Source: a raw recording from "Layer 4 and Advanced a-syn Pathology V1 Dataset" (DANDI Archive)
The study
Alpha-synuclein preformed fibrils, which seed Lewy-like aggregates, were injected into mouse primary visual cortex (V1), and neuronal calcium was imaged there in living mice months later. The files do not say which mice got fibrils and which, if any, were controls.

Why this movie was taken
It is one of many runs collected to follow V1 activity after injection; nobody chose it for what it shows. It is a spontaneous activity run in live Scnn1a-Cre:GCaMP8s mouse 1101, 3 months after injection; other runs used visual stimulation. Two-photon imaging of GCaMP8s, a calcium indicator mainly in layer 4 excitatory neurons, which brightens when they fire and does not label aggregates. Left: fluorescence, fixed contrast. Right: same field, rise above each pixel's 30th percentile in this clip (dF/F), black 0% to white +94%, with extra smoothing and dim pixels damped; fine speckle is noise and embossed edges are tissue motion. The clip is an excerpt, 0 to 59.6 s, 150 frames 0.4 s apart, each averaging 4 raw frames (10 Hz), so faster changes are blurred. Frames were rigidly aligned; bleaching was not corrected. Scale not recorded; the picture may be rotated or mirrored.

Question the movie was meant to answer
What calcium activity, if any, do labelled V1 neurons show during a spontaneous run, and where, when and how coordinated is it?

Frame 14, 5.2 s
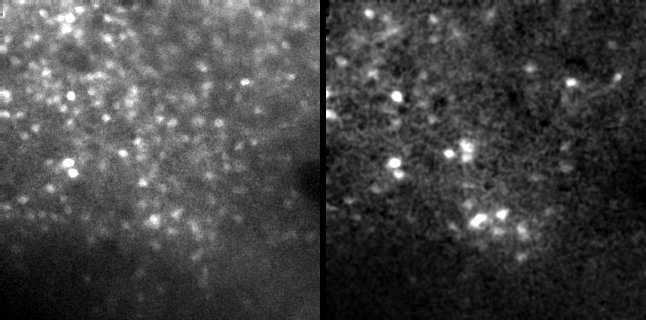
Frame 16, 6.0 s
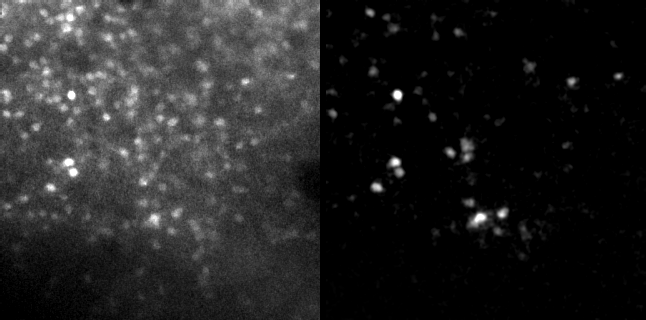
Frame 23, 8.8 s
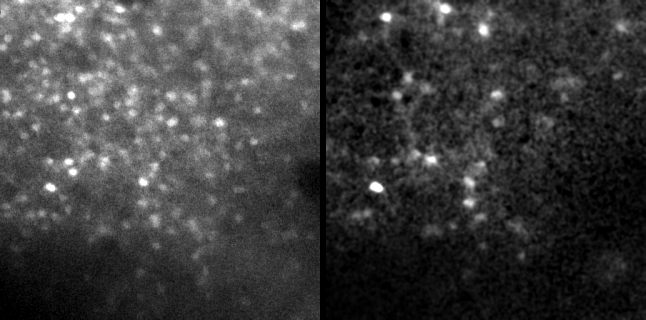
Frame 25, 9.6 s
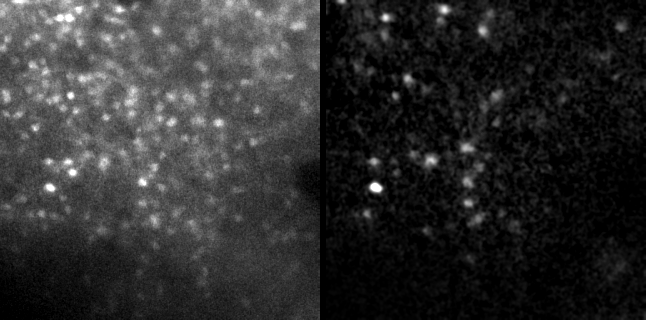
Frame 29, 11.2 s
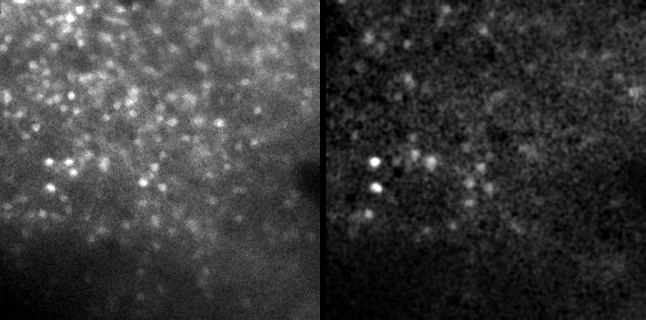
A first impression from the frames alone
One assembly (touching pair plus central cluster) appears to fire near the start and again about 50 s later. The cluster active with the pair at 4.8-6.0 s lies, within small tissue shifts, where the first two column somata fire at 56.8-57.6 s. The notes treated these as separate groups. In both episodes the same pair member leads at first and the cluster is raised alongside it. When the other pair member leads (18.4-20.4, 28.8 and 35.2 s), the cluster is mostly quiet. The pair's swap in dominance may therefore mark assembly membership: one cell fires with the cluster, and its touching neighbour mostly does not. Shared thalamic or recurrent input is a plausible cause. With two main episodes and a partial one at 59.6 s, chance is not excluded.

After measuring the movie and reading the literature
Two neurons rejoin a pair 52 s later
In a mouse's visual cortex, two of four nerve cells that lit up with a touching pair near the start lit up with it again about 52 seconds later, but both also fired once mainly with the pair's other member, and two episodes cannot show that they form a fixed group.

What is missing comes first: the claim of a recurring assembly needs many events, and this clip has two. Two or more joint bouts of A, D and E occur in 11% of independent shifts and in 28% if D and E move together. The remaining raw frames, which could settle it, were not available.

A touching pair of labelled neurons, upper A and lower B, brightens with a central group at about 4-6 s and again at 56.4-58 s. The return is real but partial. Two of four early cluster cells, D and E, are the same somata both times, at 54/75% and 62/56% above local background. The other two, C and D2, fall from 75% and 52% to 9%. F, part of the late column, is weak early and fires for over ten seconds on its own in between.

The idea that A belongs and B does not is only partly borne out. A rises before B in 2 of 2 episodes, by one or two frames. It does not lead the cluster: C, D and E start a frame before A early on, and D is active some 14 frames before A late. Both strong A bouts contain D and E, against 3 of 7 B bouts, too few to tell apart. One of those B bouts has D at 64% and E at 39% while A stays at or below 23%. Conversely, A's long moderate tail has no D or E. Only C clearly prefers A (p 0.01; E 0.11, D 0.36).

Correlations after removing the population mean are high for A-E (0.81) and A-D (0.74). Between the episodes, B rather than A correlates with D (0.54 versus 0.06). A conjunction rule, in which D and E need both pair cells, fails at frame 10, when both are high and B is at 1%.

The first episode is also field-wide, with up to a third of other active cells on. Without the named cells, early/late overlap is 3 of 21 (p 0.30). In the grating run of the same field A keeps some link to D but the trio does not appear together.

The best reading is ordinary, overlapping spontaneous co-activity. Recurrence of D and E is seen; shared thalamic, recurrent or arousal input is untested, and fibril effects cannot be tested. The nearest opened paper, PMC8376248, describes recurring ensembles with kept, lost and shared neurons in layer 2/3. What remains is one small layer 4 example. No paper from this dataset was found.

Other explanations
1. Pure coincidence of independent transients, about 17%. For: the 11-28% run-level chance above; location picked after looking. Against: 15 joint frames exceed independent and joint shifts (p 0.001 and 0.007), though frames are not independent events.

2. Strict membership (A in, B out), about 7%. For: strong A bouts 2 of 2 versus B 3 of 7; C and possibly E prefer A. Against: 2 of 2 versus 3 of 7 is far too few to separate them; B joins in both episodes; D and E each fire with B while A is low; A's 20-frame moderate tail has no D or E.

3. Conjunction (D and E need both pair cells), about 3%. For: D and E above 15% in 82% of both-on frames versus 7-30% otherwise; at matched A of 20-45%, D is 18 with B on and -4 with B off (6 and 16 frames). Against: at frame 10 D and E are 51 and 60 with B at 1; D later fires with B alone.

4. Artefact, about 3%. Against: shifts at most 0.5 px, pair template overlap 0.01, soma-sized spots. For: local neuropil rises 20-40% in episode 1, and D2 overlaps D and E, so D2 may be out-of-focus glow.

5. Fibril-driven synchrony: untestable, injection status unknown.

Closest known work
Nearest: PMC8376248 (opened, passages only). Layer 2/3 mouse visual cortex; spontaneous ensembles recur, with members kept, lost and added, and under 20% of neurons in more than one stable ensemble; circular-shift statistics. Same: a recurring core, dropouts, shared cells. Different: layer 2/3, mice not fibril-injected, 5-min sessions followed for weeks. Left as new here: only one layer 4 example, two episodes, with a touching pair compared; no new principle.

PMC8643497 (opened, passages): striatal fibrils, layer 2/3 somatosensory cortex; pair correlations unchanged when stationary, raised with whisking. Different area and layer; no named recurring group in the passages read.

PMC4974656 (opened, passages): weak spatial clustering of tuning in mouse V1 (38 um length constant); concerns visual tuning.

PMC4338011 (not opened, abstract): spontaneous V1 correlations rise under anaesthesia.

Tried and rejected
Left-panel traces of A and B: flat-topped from clipping. Whole cluster recurring: no, 2 of 4. Different cells in the two episodes: rejected for D and E by centroids. Pair bleed-through: template overlap 0.01. A as leader of the cluster: rejected, C, D and E begin by frame 9. Hypergeometric p=0.016 with the named cells was circular; excluding them 0.30. Triangles of correlated cells as special: common in all five spontaneous clips (24-516; 193 here). Grating frames 1-25 dropped in a second pass because field brightness falls strongly. rec_16238851 as replicate: different field (registered r 0.10).

Could processing make it? Projection: single plane, so no stacking, but axial blur could mix D2 with its neighbours. Averaging 4 raw frames limits timing to 0.4 s, so the 1-2 frame A-before-B lead is near that limit. Excerpting: a 60 s clip of a 300 s run, cut at 59.6 s during the last bout, gives few events and sets the 30th-percentile baseline. None would create soma-sized recurrences at the same place.

